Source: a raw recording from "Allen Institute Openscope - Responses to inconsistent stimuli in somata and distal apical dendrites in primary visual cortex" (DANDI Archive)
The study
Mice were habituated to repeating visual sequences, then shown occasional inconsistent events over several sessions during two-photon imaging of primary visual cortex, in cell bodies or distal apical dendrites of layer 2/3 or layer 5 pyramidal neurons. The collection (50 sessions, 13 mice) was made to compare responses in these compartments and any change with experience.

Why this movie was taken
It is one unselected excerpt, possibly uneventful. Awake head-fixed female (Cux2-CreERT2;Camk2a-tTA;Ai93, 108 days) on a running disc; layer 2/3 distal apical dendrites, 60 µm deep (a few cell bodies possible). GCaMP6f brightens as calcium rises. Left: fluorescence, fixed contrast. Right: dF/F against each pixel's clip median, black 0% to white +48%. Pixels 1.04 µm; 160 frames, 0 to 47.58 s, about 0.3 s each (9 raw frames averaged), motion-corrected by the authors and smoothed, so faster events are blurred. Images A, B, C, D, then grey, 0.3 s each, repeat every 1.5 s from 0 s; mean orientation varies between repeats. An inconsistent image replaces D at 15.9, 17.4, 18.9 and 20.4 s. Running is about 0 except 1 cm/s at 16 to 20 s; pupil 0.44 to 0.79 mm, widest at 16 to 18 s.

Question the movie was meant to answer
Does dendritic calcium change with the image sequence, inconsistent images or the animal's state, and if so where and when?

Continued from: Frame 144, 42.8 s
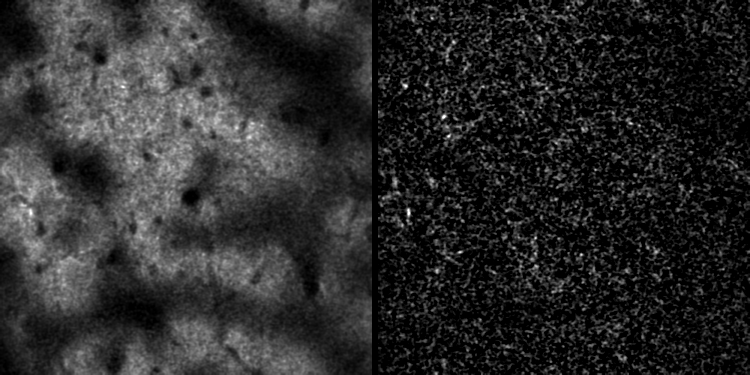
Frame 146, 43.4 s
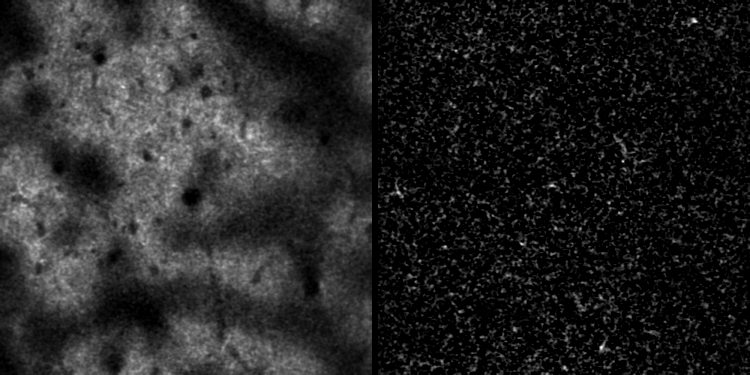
The left-edge forked dendrite fires again at 43.1 s, in grey, with other dendrites active elsewhere. A faint signal at 42.8 s shows that filling began during D. By 43.1 s both limbs, the stem and the process above it are nearly 80% above baseline, its strongest event, which again favours a dendritic or backpropagating spike. The short stretches below it that lit up with it at 12.9, 20.0 and 27.8 s do so again, as do a thin process below the central hole and several lower-edge branches, while the broad signal falls. This recurring company fits one tuft with links out of plane, or several neurons with common input.

By 43.4 s, as A begins, only about a quarter of the fork's signal and one lower-edge point remain. The loss is quick for GCaMP6f, but the residual trace lies exactly in place and neither field position nor vessel contrast changes, so calcium clearance is sufficient. The short segment seen below the fork at 42.8 s vanishes just as the fork peaks, so it is probably a different dendrite. The D just shown was the expected image, so surprise is not needed for the firing.

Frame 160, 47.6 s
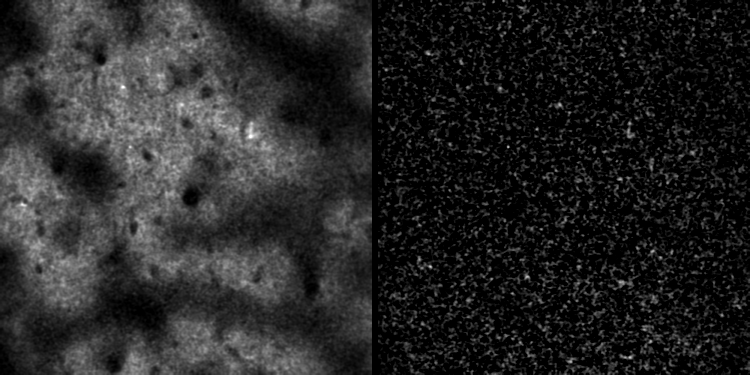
The tufts remain mostly at rest to the end of the clip, with brief activity in different dendrites. At 44.9 s, as A begins, a thin stretch beside the large upper-right vessel fills with nearby points. During C at 45.5 s it is dark, and several short stretches right of and below the central hole are bright, two of them also in raw fluorescence. This suggests local or backpropagating spikes in a few neurons, perhaps with shared input. All are gone by grey at 46.1 s, allowing time for clearance. C at 44.0 and 47.0 s brings only isolated points, so C does not reliably drive branches.

At 47.6 s, as D gives way to grey, a weak signal rises mainly in the lower tissue, with no change in vessel contrast.

Overall, the tufts combine two kinds of activity. A weak, diffuse signal follows the image sequence: averaged over all 32 cycles it is lowest at A and about 3.4% higher at C, over nearly the whole field, though single cycles vary and a few fail. On top of it, individual branches fire sparsely and recur. No repeatable surprise response appears, and one running bout cannot isolate arousal.

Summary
Layer 2/3 pyramidal neurons spread distal tufts through layer 1, where, from other work, feedback input meets dendritic inhibition. Calcium enters there during synaptic input, dendritic spikes or backpropagating spikes, and GCaMP6f reports it.

Here a weak, diffuse tuft signal rose and fell with the image cycle, peaking around C, while individual branches fired sparsely. A short lower-right segment and an arc filled together at 3.3 and 7.8 s; a different segment, beside a vessel about 30 µm away, filled at 30.5 and 33.5 s. A V-shaped dendrite fired at 10.8 s and a long process on an overlapping course at 36.2 s. The left-edge fork filled at 2.7, 12.9, 18.9–19.2, 20.0, 27.5–27.8 and 43.1 s, often with the same sites below it. A separate two-limbed dendrite beside it fired at 17.1, 19.2, 38.0 and 38.6 s. Three upper-left sites were active at 13.2 and 16.5–17.4 s, then strongest at 28.4 s, decaying over about a second.

During running and inconsistent images, many processes brightened briefly (17.4–17.7 s). The field shifted sideways by no more than about 0.2 µm and small vessels kept their contrast, so focus shifts probably explain little.

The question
Dendritic calcium does change with the image sequence. Averaged over 32 cycles, the broad signal is about 3.4% higher at C than at A, over nearly the whole field and even where no branch fires; C exceeds the preceding grey and A in 27 cycles. Two clips of the same mouse viewing flowing squares lack this 1.5 s rhythm, and another mouse viewing such sequences shows it, peaking at B to C. Single cycles vary, and it failed at 18.6 s. Indicator lag means the drive need not be C itself.

Inconsistent images gave no repeatable response: the broad signal after them stayed within the range of regular cycles, and the branches differed each time (17.4–17.7, 18.9–19.2, 20.6–20.9 s). As many branches lit at 3.3 s without surprise.

The single running and wide-pupil episode overlapped these images, so arousal and surprise cannot be separated. Branch changes were strongest at the left edge and upper left.

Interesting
1. Two neighbouring left-edge dendrites fire independently, the two-limbed one almost alone at 38.0 s. All six fork episodes began during C or D, yet most cycles passed without one. The fork may belong to a neuron that responds to a late image, but only when excitability or the cycle's orientation suits it. Its recurrence is certain; the phase preference rests on six events. Hundreds of cycles with known orientations, plus soma and tuft imaging with local NMDA-receptor block, would test drive and spike type.

2. The upper-left trio rises and decays in step (28.1–29.3 s). It followed the fork by 0.3–0.6 s at 13.2 and 28.4 s, but fired without it at 16.5 s. This could mean one neuron within the trio and separate, related input between groups. I am fairly confident of the shared decay and unsure of the wiring. Sparse labelling with volumetric tracing would test it.

3. The sequence-locked signal is diffuse rather than confined to resolved branches. It could be weak input spread over many tufts, or out-of-focus dendrites and axons of the same cells. I am confident of the locking and unsure of the source. A calcium-insensitive second fluorophore, shuffled sequences and dendrite-restricted GCaMP could distinguish these.

